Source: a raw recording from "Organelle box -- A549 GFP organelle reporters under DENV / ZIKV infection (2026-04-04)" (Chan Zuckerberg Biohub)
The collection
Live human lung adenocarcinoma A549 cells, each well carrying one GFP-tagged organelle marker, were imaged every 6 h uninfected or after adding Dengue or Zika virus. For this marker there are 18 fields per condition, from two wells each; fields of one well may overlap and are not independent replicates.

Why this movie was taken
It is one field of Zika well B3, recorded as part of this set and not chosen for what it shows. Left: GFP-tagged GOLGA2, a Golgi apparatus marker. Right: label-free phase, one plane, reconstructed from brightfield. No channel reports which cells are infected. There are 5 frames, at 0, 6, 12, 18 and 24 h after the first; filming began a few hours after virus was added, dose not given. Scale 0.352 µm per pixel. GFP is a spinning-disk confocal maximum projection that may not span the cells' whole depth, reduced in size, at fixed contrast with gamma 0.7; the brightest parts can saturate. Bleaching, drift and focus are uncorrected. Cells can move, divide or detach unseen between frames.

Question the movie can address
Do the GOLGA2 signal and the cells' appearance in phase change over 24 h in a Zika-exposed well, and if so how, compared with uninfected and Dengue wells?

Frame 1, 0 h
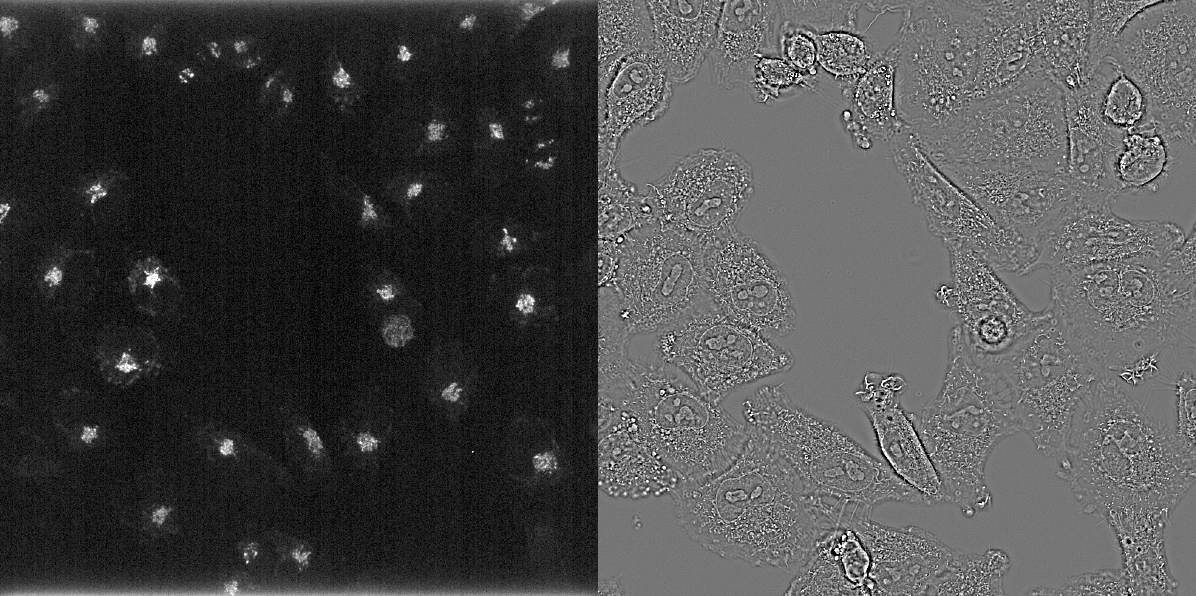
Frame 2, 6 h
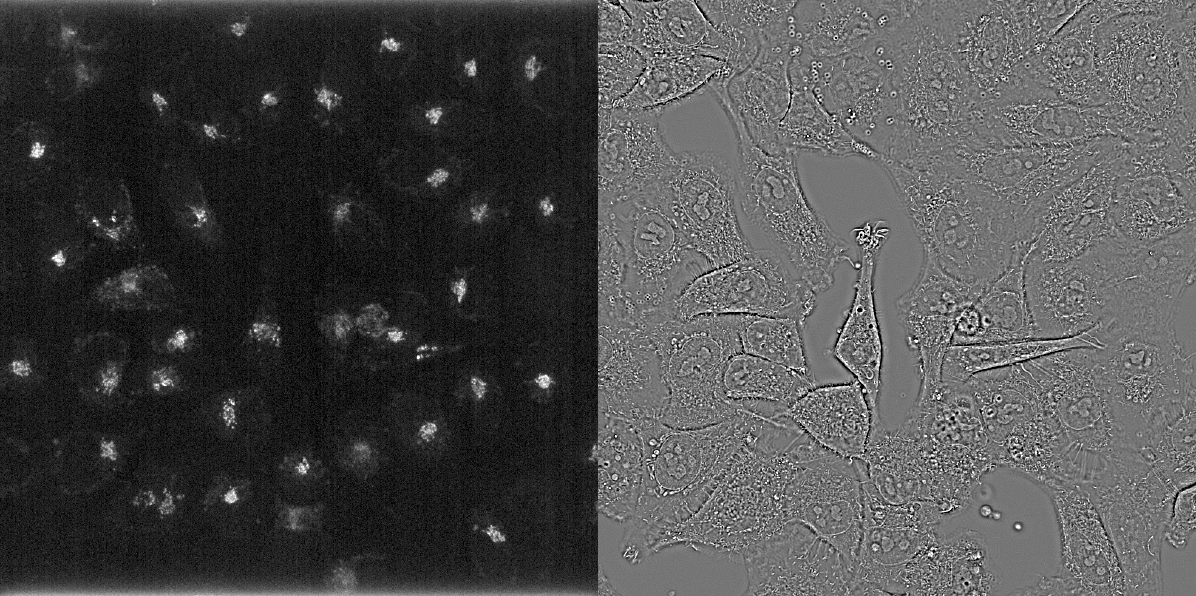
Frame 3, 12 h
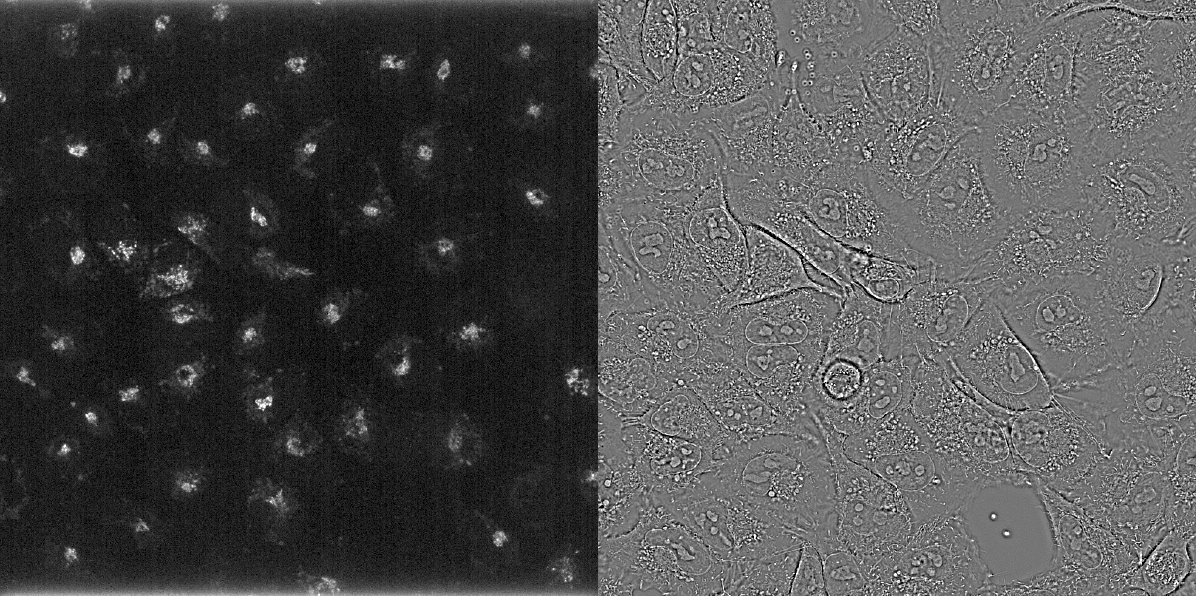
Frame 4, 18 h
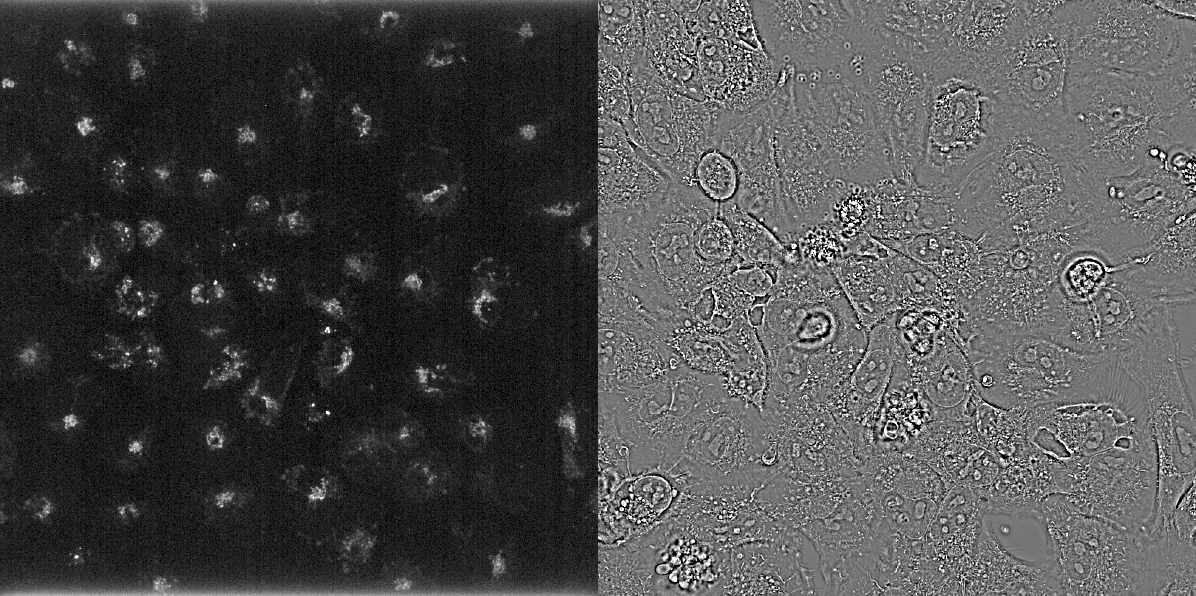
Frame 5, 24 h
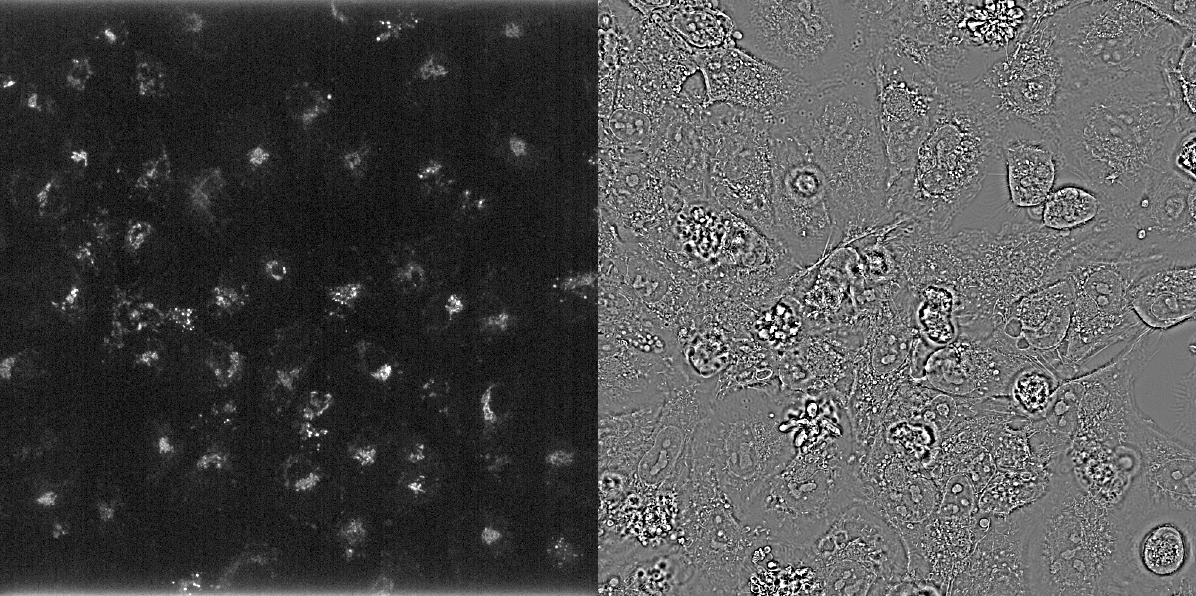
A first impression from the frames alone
GOLGA2 forms rings or crescents around dim centres, at least one apparently overlying round vesicle-like structures in phase. Seen: GOLGA2 encloses a dim core at 12 h, and more such rings or arcs are present at 18 and 24 h. The small ring at 24 h maps close to a cell with round, vacuole-like bodies in phase, while a ring at 18 h lies over an apparently flat cell. Known: in another cell line Zika builds a ring-shaped compartment beside the nucleus with Golgi at its core and around it. Inference: the rings might wrap a viral replication compartment, a swollen vacuole or the centrosome, and these possibilities may differ between cells. GM130 excluded from the core would differ from a compartment that has Golgi in its centre.

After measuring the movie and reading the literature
Some Golgi look hollow in Zika-exposed cells
In Zika-exposed lung cells, 16 of 347 Golgi outlines (0 of 221 in uninfected cells) looked like hollow rings or arcs about 4–8 micrometres across at 12–24 h of filming; this fits a known viral rearrangement, but plain loosening or break-up of the Golgi could also produce it.

The Golgi marker GOLGA2 (GM130) is normally a tight clump beside the A549 nucleus, as in most cells of both uninfected fields. In the Zika field some clumps look hollow. The first reader was right about this: the cores are truly dim after undoing the display gamma, and the rings measure about 3.5–7.7 µm.

The count comes first. In partly blind scoring, strict rings at 12–24 h were 16 of 347 Golgi objects in three Zika fields, 10 of them in the field that prompted the finding; 1 of 96 in a Dengue field; and 0 of 221 in two uninfected fields. Without the prompting field it is 6 of 190 against 0 of 221; in the second Zika well alone 2 of 70, which is suggestive only. Rings are rarer at 0–6 h (1 of 159). Repeated cells and shared wells make all p-values descriptive.

Much speaks against a stronger statement. Dengue is not distinguishable, and by the automated score has as many hits. One uninfected cell had a ring at 6 h. When each ring's own signal was cut into tiles and shuffled, equally hollow arrangements arose often: none of 16 rings reached the top 5%. That test is weak, since even the plainest ring does not pass, but chance arrangement of a loosened Golgi is not excluded; an earlier scramble that seemed to exclude it was biased. Maximum projection adds to this: fragments at different heights can merge into a ring, while a complete shell would look filled, so a dark core means a flat annulus or missing caps.

The vesicle claim holds for one ring, at 24 h, lying partly on refractile bodies of a vacuolated cell. Four of 16 late Zika rings enclose a granule-poor area; as a group the cores match ordinary Golgi regions.

Two explanations are nearly level. One is Golgi gathered around the juxtanuclear Zika compartment. In SNB19 cells GM130 moves from a compact unit to that compartment's surface and/or core, beside a bean-shaped nucleus, and a follow-up agrees. In A549, Zika replication vesicles gather at the microtubule-organising centre, in a paper without Golgi data. The other is general loosening or fragmentation, reported for both viruses. I lean slightly to the first because of the smooth rims, nuclear bays and the granule-poor cores. Golgi outside an empty core would not contradict the published work, which allows surface-only Golgi.

What is left as new is small: a live A549 example, at low frequency, of something resembling a known rearrangement. Its cause is untested. Staining for NS3 or dsRNA, ER, LAMP1 and gamma-tubulin, with the full z-stack, would decide.

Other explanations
1) Loosening or fragmentation of the Golgi (Golgi stress, early death), with pieces falling into rings by chance in projection: about 40%. For: scattered puncta in main at 18–24 h; Dengue gives as many automated hits; tile shuffles equal the rings; GM130 dispersal is reported for both viruses. Against: several smooth rims; only 1/96 strict in Dengue. 2) Golgi around a swollen vacuole or dying-cell body: about 10%, but preferred for the one ring at 24 h (278,271). Against elsewhere: no bounding vacuole seen. 3) Ordinary Golgi ribbon seen around the centrosome: about 5%. For: one uninfected ring at 6 h. Against: 0/221 late uninfected. 4) Golgi around the nucleus: real in one uninfected cell but larger than the 4.9 µm radius cap, and so not counted. 5) Display artefacts: saturation is only 55–186 GFP pixels per frame and cannot darken a core; gamma was undone. Projection remains a possible contributor, as stated.

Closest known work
Nearest: PMC8699624 (opened). Zika in SNB19 astrocytoma: toroidal viroplasm beside a bean-shaped nucleus (60% of infected cells at 24 h p.i.); GM130 goes from one compact unit to a dispersed structure on the viroplasm surface and/or at the core; the Figure 3g' caption describes Golgi surrounding it. Same: marker, virus, similar time, Golgi around a juxtanuclear body. Differs: fixed cells, another line, viral markers, Golgi often in the core too. PMC13517270 (opened): GM130 on surface and/or core again; NS3 alone recruits Golgi mainly to the surface. PMC13288479 (opened): A549; Zika and West Nile replication vesicles cluster at the MTOC in a vimentin cage; no match for Golgi or GM130. PMC8648732 (opened): GM130 expansion/fragmentation with Dengue and Zika; rings not described in passages read. PMC10754076 (opened, keyword passage only): perinuclear flavivirus ER compartments, live. PMC8435300 (abstract only): Golgi barely visible by EM. Left as new: only a live A549 GFP-GOLGA2 example with a low frequency (16/347), and no proof that it is the same structure.

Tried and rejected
Grey-level hole filling: missed gapped rings such as (278,271), took pinholes; it too did not single out Zika (main 0,1,4,3,4; Dengue 4,3,1,2,7; uninfected 0–2). Rim-coverage score: finds visible rings but also fragments, hence shuffled scoring. Spot-model scramble: seemed to exclude chance, rejected because the unmoved model recovers only 6/16 rings. Tile shuffles: did not support rings beyond chance, with low power. Phase core texture: no overall difference. Following single rings: cells move too far in 6 h; compact-to-ring change in one cell not shown. Phase correlation for drift gave unusable shifts. Second Dengue well not opened (limit of five).

